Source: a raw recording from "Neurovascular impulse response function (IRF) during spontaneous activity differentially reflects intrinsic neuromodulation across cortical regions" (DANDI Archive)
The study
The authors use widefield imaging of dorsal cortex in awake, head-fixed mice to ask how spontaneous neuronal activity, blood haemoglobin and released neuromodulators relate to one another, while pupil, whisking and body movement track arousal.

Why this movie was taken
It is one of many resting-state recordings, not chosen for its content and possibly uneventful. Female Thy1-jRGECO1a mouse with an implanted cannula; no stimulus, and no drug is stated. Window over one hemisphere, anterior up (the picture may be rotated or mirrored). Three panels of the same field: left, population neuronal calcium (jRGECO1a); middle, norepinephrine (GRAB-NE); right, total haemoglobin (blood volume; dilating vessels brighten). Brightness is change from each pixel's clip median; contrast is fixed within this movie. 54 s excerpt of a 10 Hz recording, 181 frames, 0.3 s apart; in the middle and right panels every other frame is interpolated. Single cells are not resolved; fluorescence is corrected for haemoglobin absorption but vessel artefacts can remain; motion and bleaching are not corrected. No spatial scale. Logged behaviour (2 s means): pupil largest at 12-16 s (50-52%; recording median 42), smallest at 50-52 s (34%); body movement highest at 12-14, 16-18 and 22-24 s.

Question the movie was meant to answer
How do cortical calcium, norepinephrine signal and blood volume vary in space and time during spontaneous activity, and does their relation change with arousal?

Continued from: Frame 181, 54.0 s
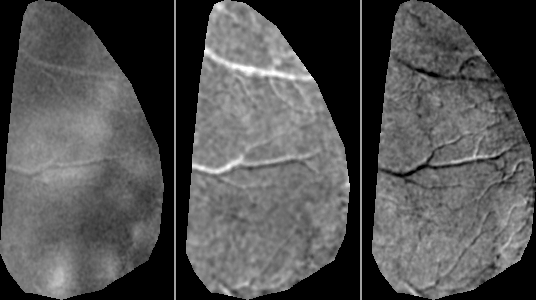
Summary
Excitatory neurons in the dorsal cortex fire in regional bouts lasting a few hundred milliseconds to about two seconds. Local activity is followed by regional blood filling about 1 s later, while shared vascular drives act on the whole window. Early on (0-10 s), bouts moved among lateral, anterior and central populations. Near the movement and pupil peak, medial-central neurons stayed active from about 12.3 to 14.7 s; blood volume fell hemisphere-wide but least over them, was deepest posteriorly at 16.2 s, and rebounded by 17.1 s, one of several swings. A second movement bout (22-24 s) recruited central and posterolateral neurons, followed by central filling. Lateral populations alternated between strong bouts and silence, especially after 30 s and as deeply at 39.0 as at 51.6 s. Fine vessels filled after nearby activity at 36.0, 41.4 and 52.2 s, though broader rises often contributed. Norepinephrine signal rose across the whole hemisphere from about 11 s, stayed 1-2.6% high until 21 s, rose again with movement at 22-24 s, and fell to its median by 29 s and mostly below it afterwards.

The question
This movie answers the question partly. Calcium is the most regional and fastest signal. Once the hemisphere-wide average is removed, blood volume follows local calcium with a peak correlation of 0.46 at 0.9 s (time-shifted controls stay below 0.07). That local relation was similar before arousal (0.42 at 1.2 s), during it (0.55 at 0.9 s) and later (0.43 at 0.9 s). What seems to change with arousal is the shared part: blood volume tended to be lower when the pupil was larger (r -0.55 over 2 s means), so calcium rose as window-wide blood fell near 13 s. Norepinephrine signal followed the pupil (r 0.83) and changed slowly and uniformly, as expected of diffuse release. The pupil match rests on one large arousal episode. In a control mouse a sensor designed not to respond to norepinephrine also rose about 1.7% with movement, and widefield GRAB-NE responses to locomotion can resemble those of GFP (PMC12119086). Release, and any constriction by it, is therefore plausible but not established.

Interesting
1. Lateral neurons repeatedly recruited a posterolateral and then an anterolateral population (38.1-39.0 and 52.2-53.4 s), but the order reversed at 46.5-48.3 s. This could be a reciprocal sensorimotor pathway or repeated whisker input. I am moderately sure of the sequences, not their cause. Whisker video, atlas registration, and silencing one area would test it.

2. Lateral neurons fell deeply silent beside active populations, then fired strongly (37.8-39.9 and 49.2-52.2 s). This could reflect up and down states or surround inhibition; equal depth at different pupil sizes, and a brief silence at 18.3 s soon after movement, argue against low arousal as the only cause. I am fairly sure the silence is regional, unsure of its mechanism. Laminar recordings with interneuron imaging could separate them.

3. Transverse vessels tended to brighten about 0.6 s after the tissue filled (r 0.44 over the clip; seen at 36.0-37.2 and 39.0-39.6 s), suggesting blood passing from arterioles to veins. Confidence is low to moderate, since displacement recurs, blood was sampled every 0.6 s and vessel types are inferred. Two-photon diameter and flow measurements, with motion correction and separate oxy- and deoxyhaemoglobin maps, would test it.

